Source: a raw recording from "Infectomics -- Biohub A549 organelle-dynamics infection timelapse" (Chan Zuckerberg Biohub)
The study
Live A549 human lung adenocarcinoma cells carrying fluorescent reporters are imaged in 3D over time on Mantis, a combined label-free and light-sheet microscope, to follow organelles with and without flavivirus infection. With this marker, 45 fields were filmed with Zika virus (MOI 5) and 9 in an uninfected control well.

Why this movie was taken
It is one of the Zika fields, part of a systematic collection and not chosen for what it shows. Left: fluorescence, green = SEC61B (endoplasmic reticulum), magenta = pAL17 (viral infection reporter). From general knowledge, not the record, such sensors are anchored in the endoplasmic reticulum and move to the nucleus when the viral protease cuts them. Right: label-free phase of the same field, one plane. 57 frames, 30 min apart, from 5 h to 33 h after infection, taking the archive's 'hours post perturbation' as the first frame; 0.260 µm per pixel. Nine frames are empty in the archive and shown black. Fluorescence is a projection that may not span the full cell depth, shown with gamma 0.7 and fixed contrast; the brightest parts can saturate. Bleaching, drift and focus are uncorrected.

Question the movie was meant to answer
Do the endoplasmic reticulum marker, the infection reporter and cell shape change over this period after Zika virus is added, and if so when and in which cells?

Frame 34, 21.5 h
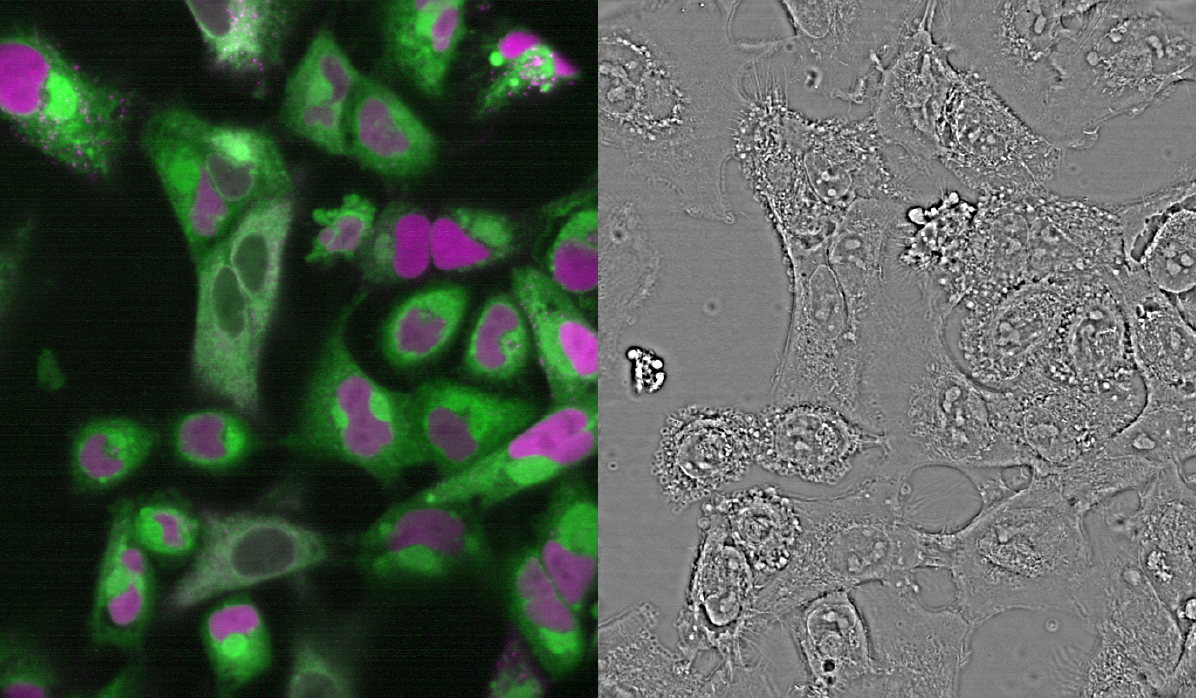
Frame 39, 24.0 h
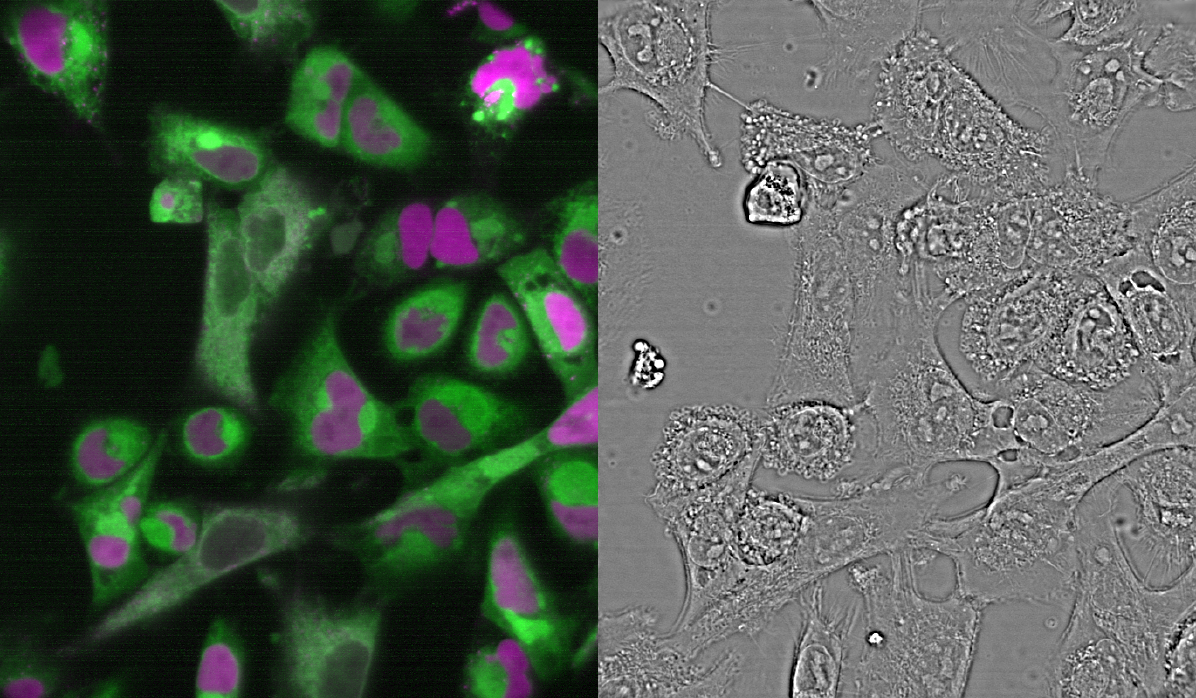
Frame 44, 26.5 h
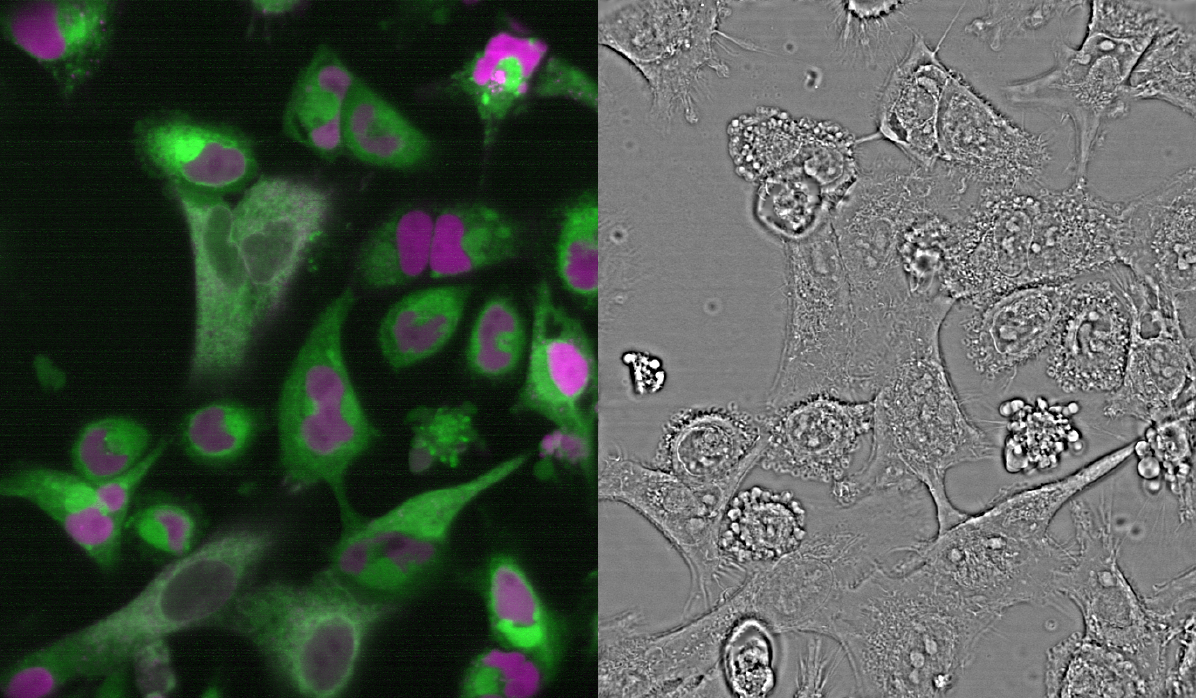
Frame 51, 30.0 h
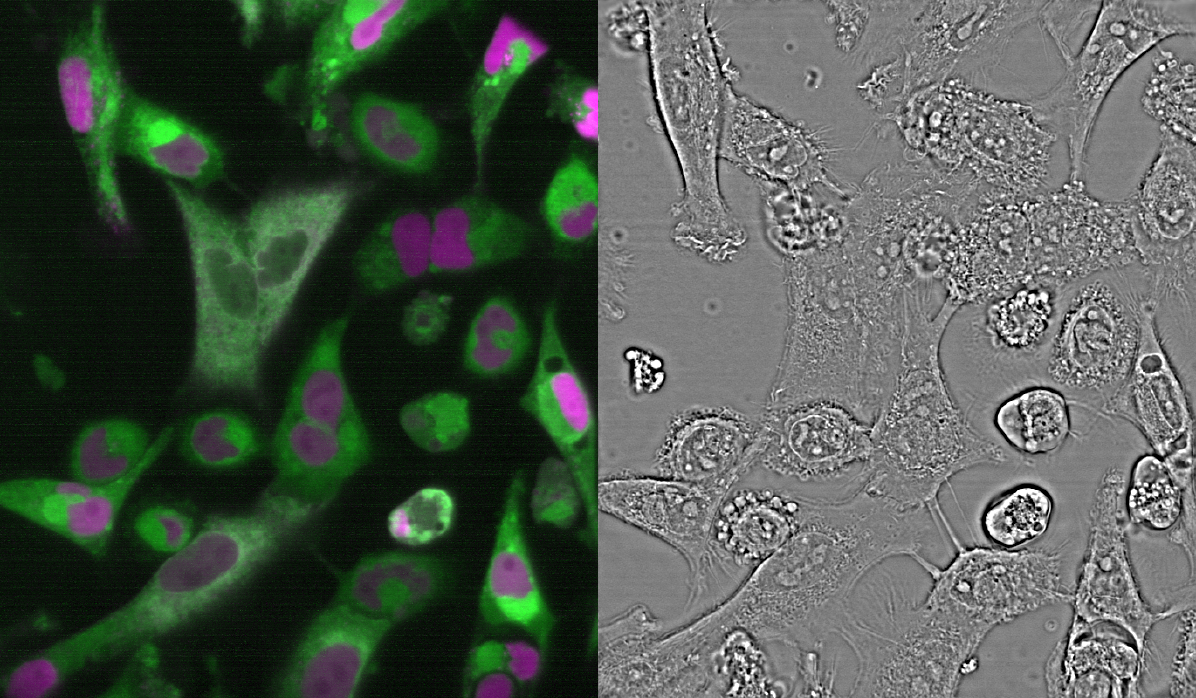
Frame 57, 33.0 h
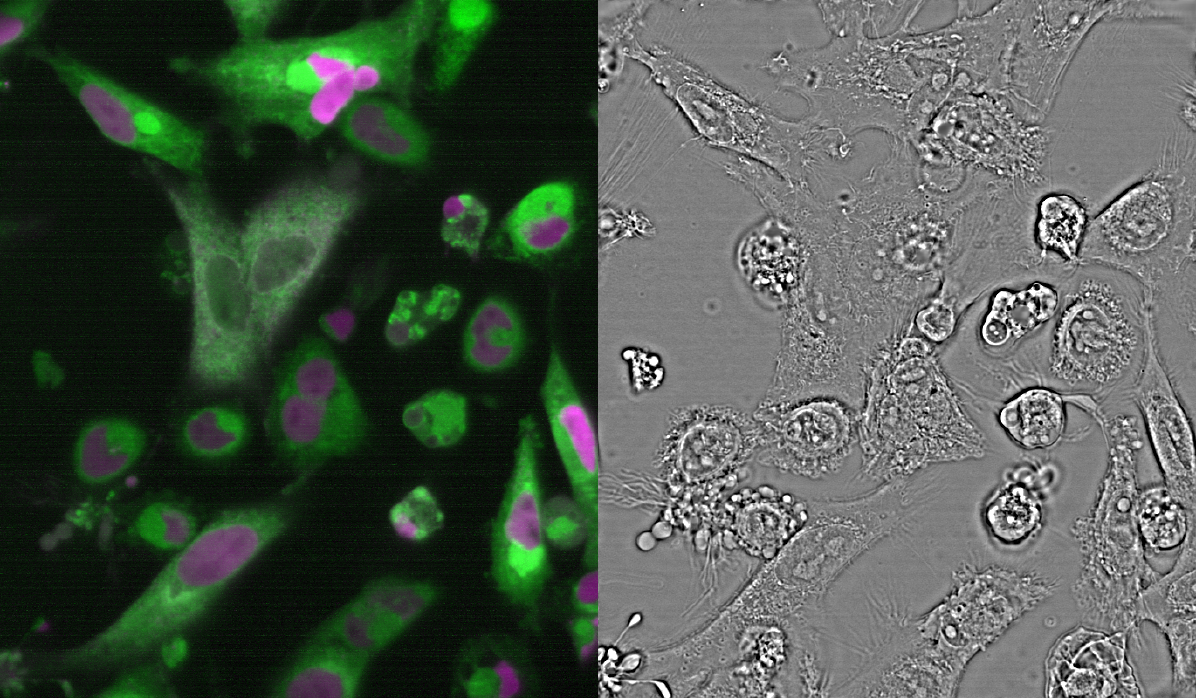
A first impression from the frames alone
An hourglass nucleus pinched by ER masses ends as two apparently separate round nuclear bodies without mitosis. At 20-24 h this cell has one continuous reporter-filled nucleus with a waist, and a dense SEC61B mass presses on each side of the waist. By about 29.5-33 h the same attached cell shows two rounded reporter-filled lobes that look distinct, with a SEC61B-containing line between them. No rounding or loss of the nuclear outline is visible in the sampled frames. The notes stop at the hourglass and do not follow this end state. Kidney-shaped nuclei beside compact ER are known in Zika-infected cells. Progression to near-fission driven by an ER or cytoskeletal ring would go further. Inference: the ER masses, or microtubules and filaments that organise them, may constrict the nucleus. A thin link or overlapping lobes could give the same projection.

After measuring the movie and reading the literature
Zika-exposed nucleus folds into two lobes
In one Zika-exposed lung cell, a single nucleus with dense lumps of endoplasmic reticulum in its notches ends as two round lobes without the cell dividing, but the flattened images cannot show whether the lobes really came apart.

The test that would settle this, a search for a nuclear bridge in 3D, could not be run: the movie is a projection that may omit part of the cell depth. Overlapping lobes can hide a gap, and a bridge outside the projected depth could be missed. So the report keeps the shape change and not the split.

In this Zika-exposed field one cell, whose infection reporter has moved into the nucleus, keeps a single interphase nucleus while dense SEC61B-positive endoplasmic reticulum gathers beside it. The nucleus is first an oval beside one mass, then an hourglass between two. From about 27 h the left mass flattens into a wedge that enters the waist, and the right mass loosens outside. By 30-33 h the nucleus is two rounded lobes with a SEC61B line between them. Every non-black frame from 13 to 57 was followed: no rounding, no loss of nuclear fill, steady nuclear area.

The first reader is right about shape, but "separate" is not shown. At 28-29 h the direct line between lobes falls to 47-72% of lobe signal while a path round the wedge keeps 96-99%, matching a visible broad bridge. Later the path is 85-97%. A pair of nuclei from two different cells gives 17-91%, often above 60% even with a thin visible gap, so after about 29.5 h joining and contact cannot be told apart. A fading strip in the last frames leaves splitting possible.

Similar changes were followed in one cell each in 2 of 3 other Zika movies, chosen by eye. In B4 a notched nucleus becomes two ovals beside ER masses, and the link falls unevenly to 36% before the cell dies. In A3 two apparent bodies look like one bent nucleus half an hour later, though the path measure does not register that change. In 0 of 2 control movies was compact ER seen in a nuclear notch, but few frames were viewed and control nuclei are also lobed. Frequency, and dependence on virus, remain unknown.

The best reading is one folded, still-joined nucleus. That ER or its filaments push is inference from position and timing only; ER might fill grooves made by other forces.

No paper accompanies the record. The nearest opened paper follows ER and a similar reporter in dengue-infected cells and, in the passages read, does not describe nuclear pinching. Search texts, not opened, describe juxtanuclear clustering of Zika vesicles in A549 cells. What is left is a time course of a known kind of nuclear deformation.

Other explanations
1. True splitting without mitosis (about 15%). For: two rounded lobes, an ER line between them, a fading strip at frames 56-57; in B4 the link falls to 0.36. Against: path of at least 0.85 in every frame measured in this cell; a faint link visible in B4 at frames 49-51 (though blur between close bright bodies could give it). Test needed: 3D stack; not available.
2. Two overlapping or fused cells (about 4%). For: two nuclei from different cells in this field come to look similar. Against: this nucleus is a single body from about frame 4 to 45 and no second cell arrives.
3. Unsampled mitosis (<2%). Against: every frame 30-57 was followed at 30 min, with no rounding or loss of nuclear fill.
4. Early apoptotic fragmentation (about 4%). For: neighbours die late and the B4 cell dies after its change. Against: this cell stays spread and unblebbed to frame 57.
5. Ordinary A549 lobulation unrelated to virus (possible contributor, not excluded). For: lobed and multi-part nuclei in both control movies. Against: no compact SEC61B mass in a notch in the control frames viewed. Test needed: blind count; not done.

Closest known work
Nearest opened: PMC9640912 (keyword passages only): live dengue infection with an ER-anchored, protease-released nuclear reporter plus an ER marker. Same: reporter logic, ER signal rising with reporter translocation. Differs: passages returned do not discuss nuclear pinching. 
PMC10766649 (opened, keyword passages only): SUN2 links cytoskeleton and nucleoskeleton and supports flavivirus replication organelles; relevant to mechanism; no nuclear splitting in the passages returned.
PMC13288479 (not opened; search text): Zika replication vesicles cluster on one side of the nucleus in A549 and other cells, with aggresomes.
PMC13517270 (not opened, budget ended; search text): Zika NS3 drives a juxtanuclear ER replication compartment.
PMC12968617 (not opened; search text): vimentin cage in dengue and Zika infection.
Kidney-shaped nuclei in Zika-infected cells are recalled from memory and not retrieved.
Left as new, within what was read: a time course of one nucleus going from notch to hourglass to two lobes with ER in the cleft.

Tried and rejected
Neck chord as proof of separation: rejected after frame 50, since lobes fold over each other and it widens again. Path intensity as proof of continuity: limited, since a pair of nuclei from different cells gives up to 0.91. Earlier versions of that control were mis-seeded: a check picked wrong or distant bodies and a check used guessed centres; frame 52 of a check is also unusable because the seeds fell on dim signal. A3 reversal: visible by eye, not supported by the path measure. A blind count of split or lobed nuclei in Zika versus control was not done. 3D stack not available.

